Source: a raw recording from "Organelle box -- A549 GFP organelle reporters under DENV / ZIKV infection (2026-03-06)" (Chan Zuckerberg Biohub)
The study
Live human lung adenocarcinoma cells (A549), each well carrying one GFP-tagged organelle marker, were imaged every 6 h in two uninfected wells, a dengue-infected well and a Zika-infected well. The collection allows organelles and cell appearance to be compared across these conditions; with this marker there are 9 dengue, 8 Zika and 17 control fields.

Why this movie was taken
It is one field of the dengue well (C6), not chosen for what it shows. Left: GFP-tagged PEX3, a peroxisome marker, as the archive's maximum projection, which may not span the whole cell depth (spinning-disk confocal; gamma 0.7, fixed contrast, brightest parts can saturate). Right: label-free phase, reconstructed from brightfield, one plane. 0.353 µm per pixel. Only 4 frames, at 0, 6, 12 and 18 h after the first; filming began a few hours after virus was added, exact time and dose not given. No channel reports which cells are infected. Cells can move, divide or detach unseen between frames. Bleaching, drift and focus are uncorrected. Fields of one well may overlap and are not independent replicates.

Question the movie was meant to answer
Do the amount, brightness or distribution of the peroxisome signal, or the number and appearance of the cells, change over 18 h in a dengue-exposed well, and if so how?

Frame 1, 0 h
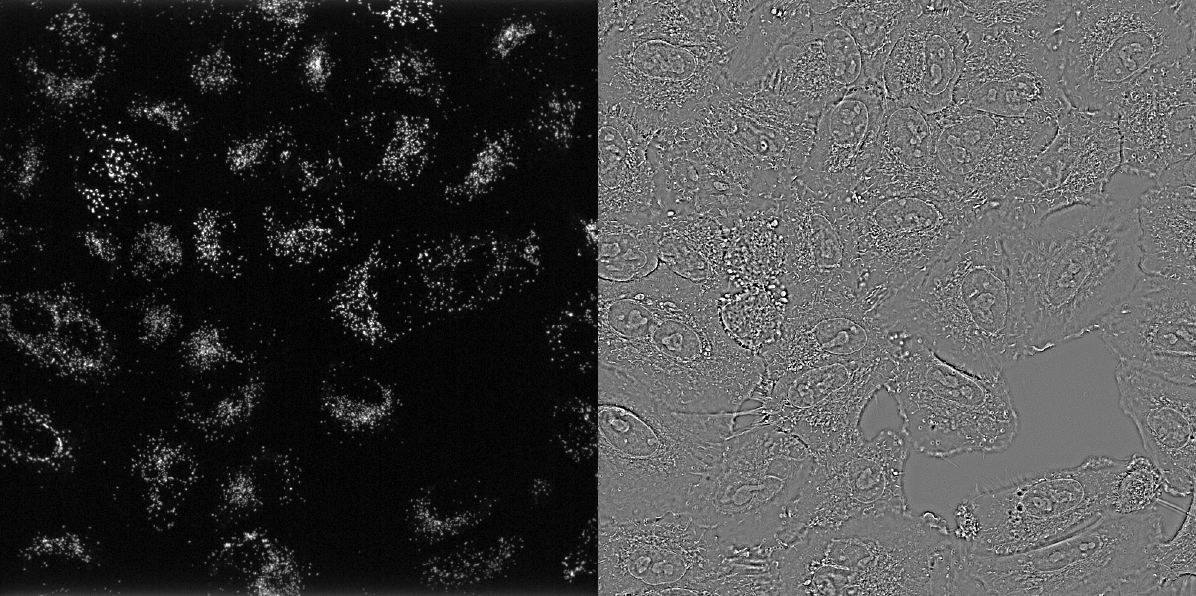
These A549 cells form a flat epithelial sheet, with GFP-PEX3 marking their peroxisomes, the small organelles that break down very-long-chain fatty acids, make ether lipids and handle hydrogen peroxide. PEX3 sits in the peroxisomal membrane and docks PEX19, which delivers newly made membrane proteins. Peroxisomes also carry some MAVS, an antiviral signalling adaptor, and in other studies flavivirus capsid bound PEX19 and lowered peroxisome number, although for Zika capsid the loss did not need that binding (PMC8874546). The experiment can therefore ask whether dengue exposure depletes, rearranges or spares this population, and whether cells are lost.

Most cells look well spread and intact, with oval nuclei, clear nucleoli and a sheet broken by one large cell-free gap and a few small ones. Each holds many separate peroxisomes, often gathered in a crescent beside the nucleus and thinning toward the edge, with little diffuse GFP, so the reporter is mostly on organelles. One cell has larger, brighter puncta than its neighbours, so cells already vary at the start. Two adjacent compact, coarsely granular cells pack fine puncta into round clusters; they may be daughters of a recent division or stressed cells. A small blebbed fragment at the edge of the large gap carries no clear puncta and could be debris or a retracting cell edge. Infection cannot be assigned to any of them. Since virus was added hours earlier, this is an early-exposure reference, not a pre-infection baseline.

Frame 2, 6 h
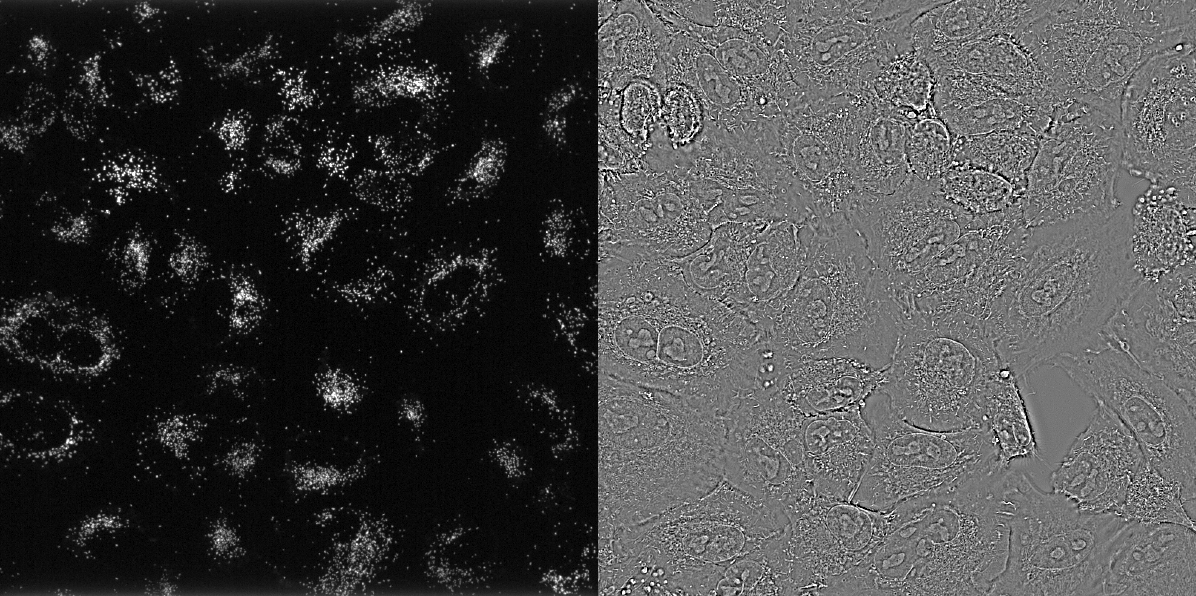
The epithelial sheet stays alive and mobile, and its peroxisome population is retained. Neighbouring cells have spread or moved into the large cell-free gap, leaving about a fifth of its area open, as expected of motile A549 cells with free space. GFP-PEX3 remains in many separate puncta per cell, with no obvious loss or diffuse release, so there is no sign yet of the depletion reported with flavivirus capsid. Several clusters look denser or brighter, but cell shape alone could pack organelles together. Peroxisomes now ring the nucleus more clearly in the spread cell beside the gap, and still surround both nuclei of what appears to be a binucleate cell.

The two compact granular cells are gone from their place. Two flat neighbouring cells now lie there, each with a peroxisome cluster close to where theirs were, which favours respreading over death, though detachment is possible. A new tight pair of compact cells, probably post-division daughters, shares fine puncta, and several compact cells elsewhere show that rounding is continuing. One of them, beside a small remaining opening, is coarse and studded with blebs yet keeps a dense peroxisome cluster; it could be dividing, stressed or dying. Infection cannot be assigned to any of these cells.

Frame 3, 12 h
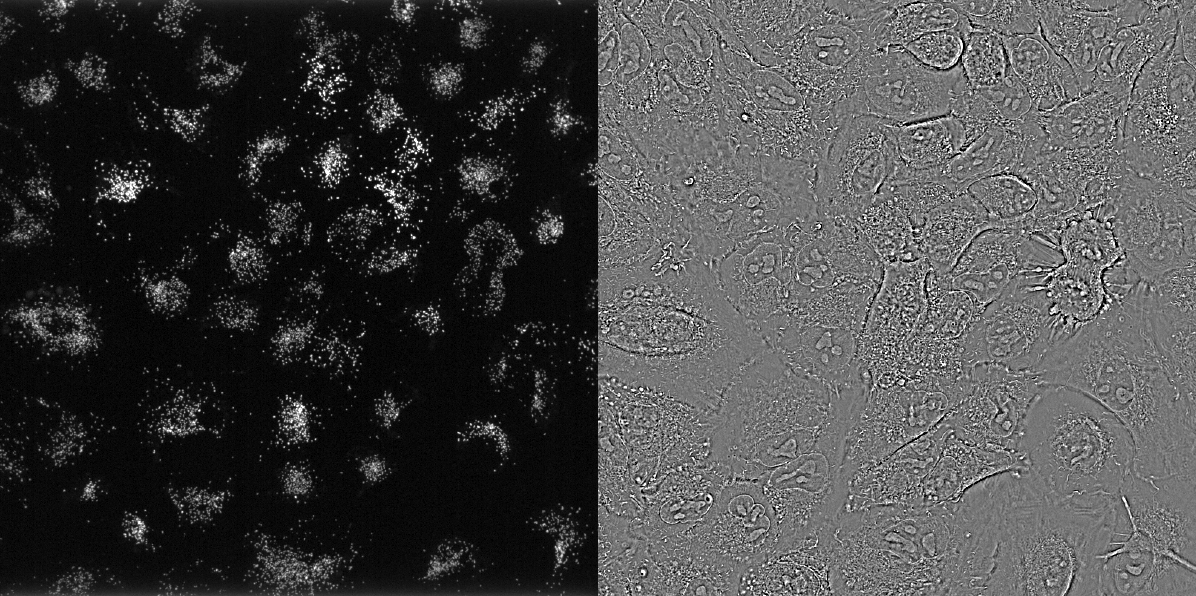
The sheet is still closing: the remaining gap has been filled, and one spread cell near that site holds its peroxisomes in a crescent beside the nucleus. Two compact sister-like cells lie pressed together, ringed by straight retraction fibres, the adhesive tethers left when a cell rounds up for mitosis. They have very probably just divided. Fine GFP-PEX3 puncta lie in both, so each daughter inherited peroxisomes, but not evenly in this projection: one holds them all around its nuclear region and carries about 1.7 times the signal of the other, whose puncta lie mainly along one side. The tight pair seen at 6 h has given way to flat cells, which fits daughters respreading, although the link was not filmed. The blebbed cell of 6 h is also gone, with a flat cell and a compact peroxisome cluster near its place.

The apparently binucleate cell has drawn into a dense, lens-shaped body in which its nuclei cannot be made out, and its peroxisomes have come in with it. Peroxisomes elsewhere remain numerous and separate, without obvious diffuse GFP. Clusters have moved and changed shape with their cells, and more of them are compact than at 0 h. A few cells still carry coarser, brighter puncta. This gives no visible support for widespread depletion, but a loss confined to a few infected cells could be missed. A star-shaped cell with thin processes may be retracting; its cause is unknown.

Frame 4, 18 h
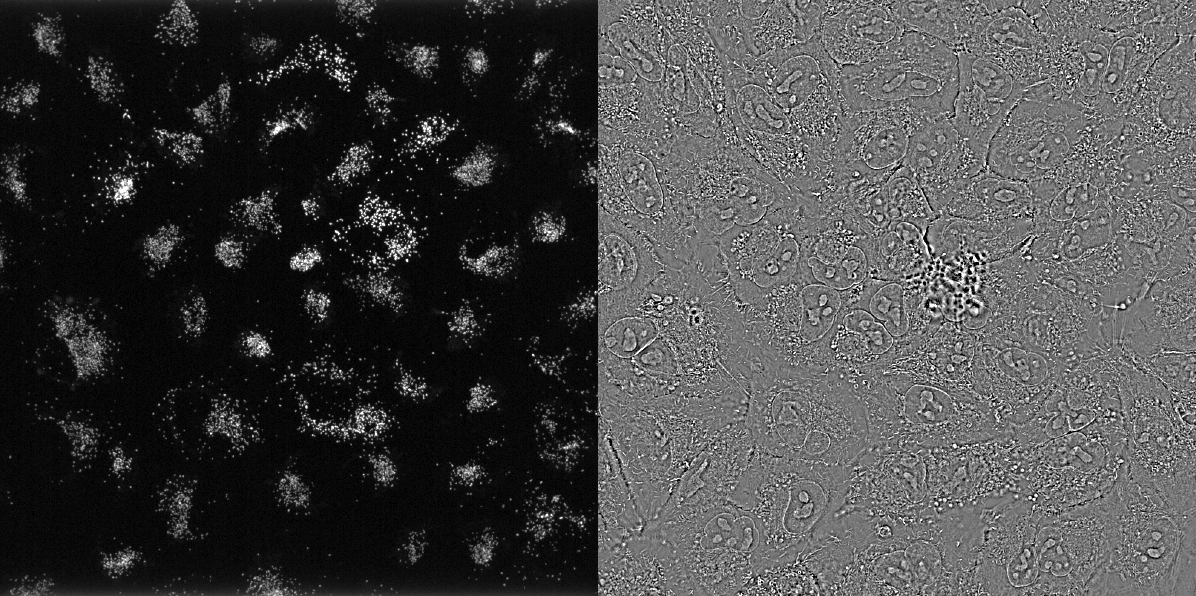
The main change is that peroxisomes have drawn in. Many cells now hold them as one tight cluster on one side of the nucleus, often lodged in a notch of it. About half the clusters now keep most of their nearby GFP-PEX3 within roughly 5 µm, against about 15% at 0 h. Such clusters are expected where microtubules converge on the centrosome, and crowding may help. Two other fields of this well tighten similarly although they still have free space, while three uninfected fields do not, so crowding alone is a poor explanation. Flaviviruses are known to gather their replication membranes on one side of the nucleus, at the microtubule-organizing centre in A549 cells infected with Zika or West Nile virus (PMC13288479); peroxisomes might be carried along, but that is a guess. Notched nuclei also occur in an uninfected field, so they do not identify infection.

The cell that was contracted at 12 h is flat and binucleate again, its peroxisomes now massed on one side of the nuclei rather than ringing them as at 6 h. Where the two ringed daughters sat, cells are flat and their retraction fibres are gone, supporting respreading. Peroxisomes remain abundant; cells with coarse, bright puncta persist, and two cells show short bright streaks, perhaps aligned or elongated peroxisomes.

The sheet stays confluent. A coarse, blebbed, out-of-focus body lies over flat neighbours and may be a dying cell or its debris. Few puncta overlap it, and these could belong to the cell beneath. Its origin was not filmed, and dengue is only one possible cause.

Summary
Peroxisomes handle lipids and hydrogen peroxide, and PEX3 helps insert their membrane proteins, so GFP-PEX3 puncta report where these organelles lie. At 0 h, hours after virus was added, A549 cells formed a sheet with one large gap and a few small ones, and most carried many separate peroxisomes beside or around the nucleus. By 6 h neighbours had spread or moved into most of the gap. By 12 h it was closed, and a pair of daughters ringed by retraction fibres had shared out fine peroxisomes. By 18 h flat cells occupied that site, consistent with the daughters respreading. Compact, granular or blebbed cells came and went, mostly giving way to flat cells, and a blebbed body over the sheet at 18 h may be a dying cell or debris. Two things dominated: a living sheet that retained its peroxisomes, and a progressive gathering of those peroxisomes into tight clusters on one side of the nucleus.

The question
The movie answers partly. Peroxisome clusters, roughly one per cell, rise from about 47 to 53, so cell number probably rises modestly through division, immigration or both; no death was filmed. Total GFP-PEX3 signal rises by about a fifth, so there is no general depletion, and no obvious diffuse GFP appears. It rises less than in three uninfected fields (35–44%), in which cluster number also grows more.

Distribution changes most. Clusters holding over 60% of their nearby signal within about 5 µm go from 15% to 27, 38 and 55% at 0, 6, 12 and 18 h. Two other fields of the dengue well, with free space and little gain in cluster number, reach about 70% at 18 h; three uninfected fields stay near 26–38%. Crowding alone therefore does not explain the tightening, and a dengue effect is plausible. It is not proven: one dengue well was compared with two control wells, fields are not independent, and no channel shows which cells are infected. Loss in a few infected cells or later effects remain possible.

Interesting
1. Peroxisomes converge beside the nucleus, most strongly by 18 h. One cell with coarse peroxisomes seems to show it individually: half its signal lies within about 9 µm of the cluster centre at 0 h and 4 µm at 18 h, though its identity across 6 h gaps is inferred. Zika and West Nile viruses cluster replication membranes at the microtubule-organizing centre of A549 cells (PMC13288479), so peroxisomes might be swept along; dynein transport or cell contraction without infection could also do it. Film every few minutes with a centrosome marker, perturb dynein, stain for dengue antigen, and measure all fields.

2. Coarse, bright puncta persist in some cells. They could be enlarged peroxisomes from weak fission, clustered organelles, or inherited differences in PEX3 expression. The brightest puncta become about 1.5 times as numerous over 18 h, but they increase at least as much in the uninfected fields, so this does not point to dengue. Resolve them with PMP70 or catalase staining.

3. In the 12 h daughters, fine peroxisomes lie around the nuclear region of one cell and mainly along one side of the other, with about 1.7 times more signal in the first. In HEK293 and HeLa cells peroxisomes gather at the spindle poles, proposed to give daughters equal numbers (PMC2633614). This pair may be unequal, or the projection may miss part of one cell. Film divisions in three dimensions with a DNA marker and count peroxisomes per daughter, in infected and control wells.

